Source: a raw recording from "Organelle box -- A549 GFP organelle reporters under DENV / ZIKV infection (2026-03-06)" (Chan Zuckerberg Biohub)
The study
Live human lung adenocarcinoma A549 cells, each well carrying one GFP-tagged organelle marker, were imaged in 3D every 6 h on a spinning-disk confocal in two uninfected wells, one dengue-infected well and one Zika-infected well.

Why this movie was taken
It is an uninfected control field (well A2), one of 16 uninfected fields with this marker, for comparison with 9 dengue and 9 Zika fields. It was not chosen for what it shows. Left: GFP-TOMM70, marking the mitochondrial outer membrane, as a maximum projection that may not span the cells' whole depth (gamma 0.7; brightest parts can saturate). Right: label-free phase of the same field, one plane, reconstructed from brightfield. 0.353 µm per pixel, each panel about 210 µm wide. Four frames, at 0, 6, 12 and 18 h after the first; in infected wells filming began a few hours after virus was added. The frame listed as 3 had no cells in focus and is black (whether numbering starts at 0 or 1 is not stated). Contrast is fixed across movies; bleaching, drift and focus are uncorrected. Cells may move, divide or detach unseen between frames. Fields of one well may overlap and are not independent replicates.

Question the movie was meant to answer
Without virus, what do the mitochondria and the cells look like over this period, and what, if anything, changes?

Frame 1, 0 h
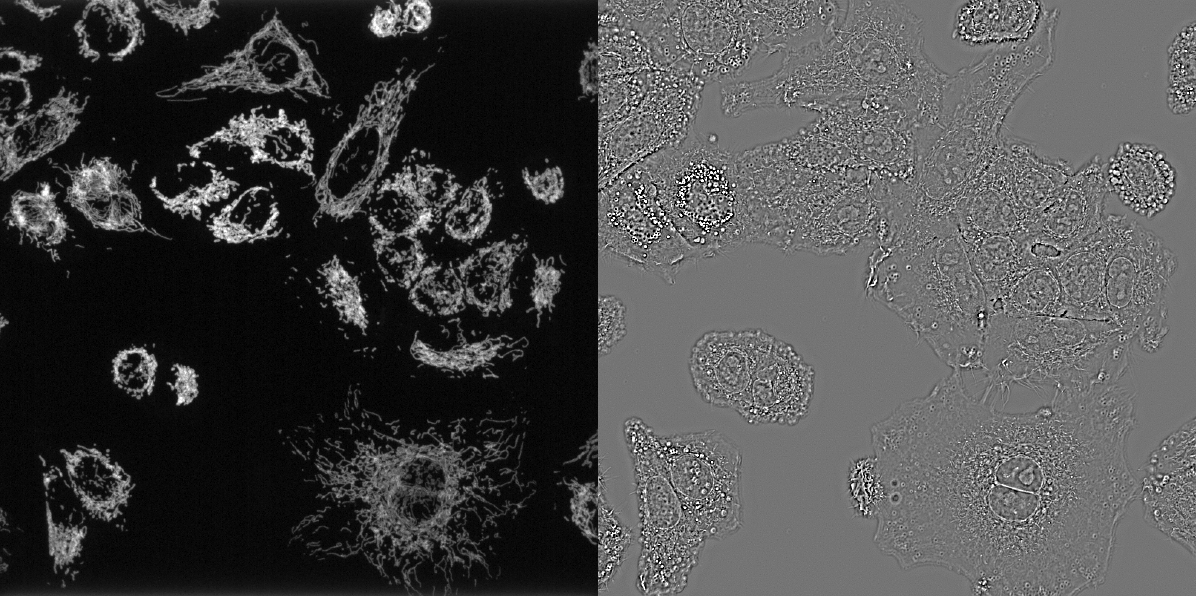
These are A549 lung epithelial cancer cells, and GFP-TOMM70 outlines their mitochondria. TOMM70 is an outer-membrane receptor that accepts chaperone-bound precursor proteins for import; it also takes part in antiviral signalling through MAVS. In animal cells generally, fusion by mitofusins and OPA1 and fission by DRP1 set mitochondrial length, while microtubule transport spreads the organelles. Dengue and Zika have been reported to disturb this balance, toward elongation in some studies and fragmentation in others, so this virus-free field shows how much cells vary and change without infection.

The cells form loose islands with open substrate between them, leaving room to spread and divide. Their mitochondria already differ widely: stretched cells align long filaments along their axis, while compact cells pack short, crowded ones around the nucleus. In the isolated pair, one cell's mitochondria ring its nucleus and its neighbour's form a dense cap; they may be sisters, but no division was seen. One very large, flat cell appears binucleate, with two nuclei pressed together and no boundary crossing its cytoplasm, and its separate filaments radiate outward, probably after failed cytokinesis or cell fusion. Short or clustered mitochondria therefore cannot by themselves indicate infection, and crowding in thicker cells may hide true length.

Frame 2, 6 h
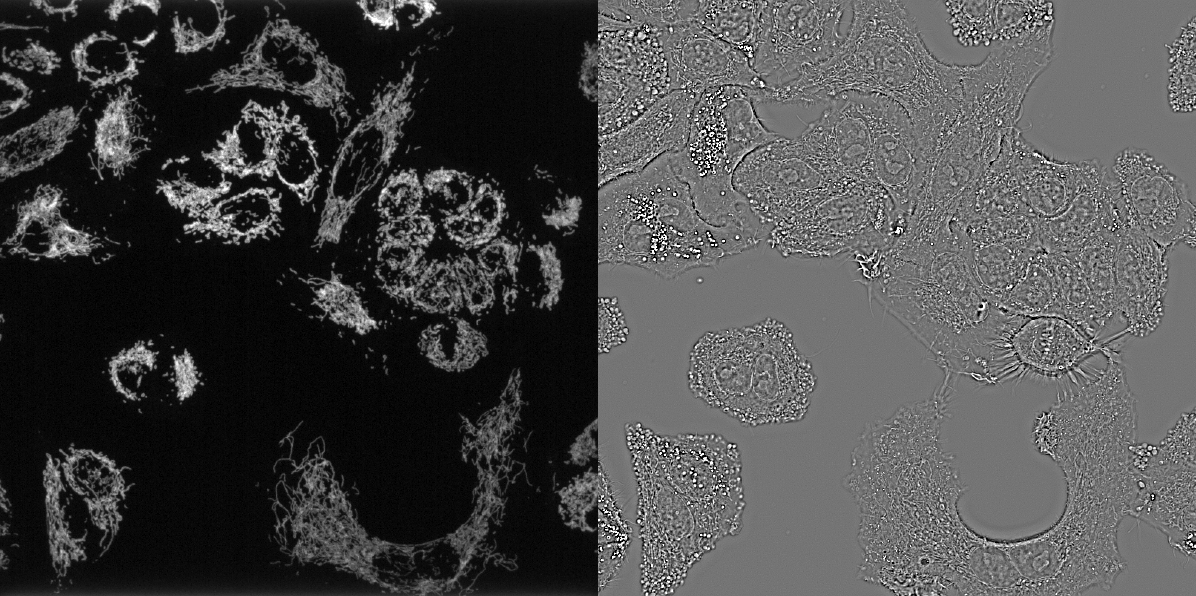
Without virus, these cells keep remodelling their shape, and their mitochondria follow. The giant cell has withdrawn from the substrate where its nuclei lay, opening a gap of about 1,400 µm² and leaving a crescent whose two arms still reach toward the island. Its smooth, concave edge suggests actomyosin tension strung between anchored arms, perhaps as the cell polarises to migrate. Both nuclei have moved about 26 µm to the base of the crescent, in apparently continuous cytoplasm, supporting the binucleate reading. Its mitochondria remain long filaments but now bundle along the arms, probably carried by reorganised microtubules, with no clear sign of fragmentation.

Just above it, an island cell has entered mitosis. It has rounded up on spiky retraction fibres, and phase shows a bar of condensed material across its middle, most likely a metaphase plate seen edge-on. Its mitochondria form a compact ball with a slot about 11 µm long at the same place, so the chromosomes and probably the spindle exclude them from the centre. In the brightest cluster, a second nuclear hollow is now clear; division or rearrangement could explain it. At the island's outer rim, a compact cell with a granular edge has flattened against its neighbours. The isolated pair largely keeps its ring-and-cap arrangement, so compact mitochondria can persist for hours in uninfected cells.

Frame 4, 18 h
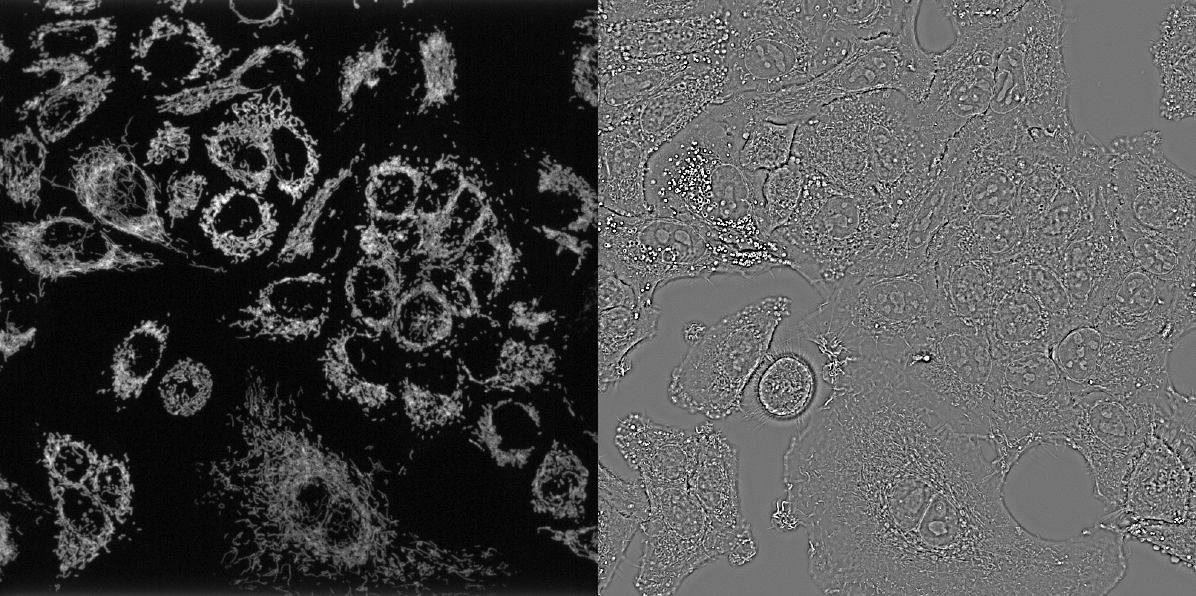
Since 6 h the cells have crowded and apparently proliferated, while their mitochondria stay diverse. Cells now cover about 90% of the field, up from 72%, through some mix of spreading, immigration and division. The giant cell has re-spread as a binucleate flat cell, its TOMM70-labelled filaments again fanning outward with shorter pieces toward the edge, so its mitochondria probably redistributed along re-extended microtubules. It did not simply return: its nuclei now lie about 40 µm from their 6 h position, and a smooth, nearly round clearing of about 650 µm² remains beside it, overlapping the earlier gap and now bordered by neighbours too. The crescent was transient, but the cell moved and the opening closed only partly.

Where the isolated pair lay, one cell has flattened and elongated, while its neighbour is a sphere on fine retraction fibres, its thread-like mitochondria surrounding a central gap. Mitotic rounding is likely; the intact mitochondria argue against advanced death. The cell in probable metaphase at 6 h is no longer round, so it has probably divided and re-spread, though no daughters can be assigned. Beside the bright cluster, one bright cell is replaced by two small, compact ones of similar size, plausibly its daughters. The lower-left group now shows three nuclear hollows, also suggesting division.

The remaining bright cells keep short, tortuous mitochondria beside a cell full of long, thin ones, so this variation persists without virus and without clear field-wide fragmentation or elongation.

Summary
A549 cells continually rebuild their shape, and their mitochondria, marked by GFP-TOMM70, are rearranged with it, probably by microtubule transport alongside fusion and fission. At 0 h, loose islands contain stretched cells with aligned filaments, compact cells with crowded perinuclear mitochondria, and a giant, apparently binucleate cell with a radial array. By 6 h the giant cell has withdrawn into a crescent, bundling its filaments along two arms. An island cell above it has rounded on retraction fibres, its mitochondria forming a ball split by a slot where phase shows a probable metaphase plate. By 18 h the giant cell has re-spread with its filaments fanning outward, but it has shifted about 34 µm from its starting place, and a smooth round clearing persists beside it. The mitotic cell has probably divided, while another cell has rounded where the isolated pair lay. A bright cell seems replaced by two small ones, probably daughters. Cells cover about 71%, 72% and 90% of the field at 0, 6 and 18 h, by spreading, immigration and probably division. No separation of daughters was seen, and the 12 h state is unknown.

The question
The movie answers this partly. Without virus, mitochondria range from long filaments to short, tortuous or perinuclear forms, and all three usable frames show this range. Cell density, shape and mitotic rounding change; cover rises mostly between 6 and 18 h, and three other uninfected fields also fill over the same period. The mitochondria follow individual cell shapes, with no obvious field-wide shift toward fragmentation or elongation and no clear wave of cell death. Mean length between branch points or ends was about 2.1, 2.1 and 2.0 µm, within the spread of those other fields; crowding limits this measure, so small trends could be missed. The bright cluster dims by about 15% per mitochondrial area, but the giant cell and central island do not, so general bleaching is unlikely; flattening, local focus or dilution of the tag could explain it. One field, a 12 h gap and possibly incomplete projections limit the answer. It cannot show what either virus does.

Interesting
1. Neighbours in the bright cluster share short, tortuous, strongly labelled mitochondria through 18 h. They may be a clone with an inherited mitochondrial state, or high GFP-TOMM70 expression may alter morphology. Another field of this well also has a patch of very bright neighbours with crowded, tortuous mitochondria. Persistence is fairly certain, the cause uncertain. Lineage tracking, and comparing expression with the morphology of untagged mitochondria, would test this.

2. Upper-left cells packed with refractile granules, perhaps lipid droplets or lamellar bodies, overlie long, thin mitochondria, notably at 18 h. Fused networks support fatty-acid oxidation in starved fibroblasts, so the two may be linked. Confidence is low, with few cells. Lipid and lamellar-body dyes, with an oxidation inhibitor, would test it.

3. The giant cell emptied its middle by 6 h and had re-spread to one side by 18 h, keeping both nuclei and a filamentous network while a rounded clearing remained. This suggests local actomyosin contraction that moves mitochondria without requiring their fragmentation, and perhaps tension that keeps the clearing's rim smooth as neighbours close in. The shape change and displacement are certain, the mechanism a guess. Minute-scale imaging with actin and microtubule labels, plus myosin inhibition or nocodazole, would test it.

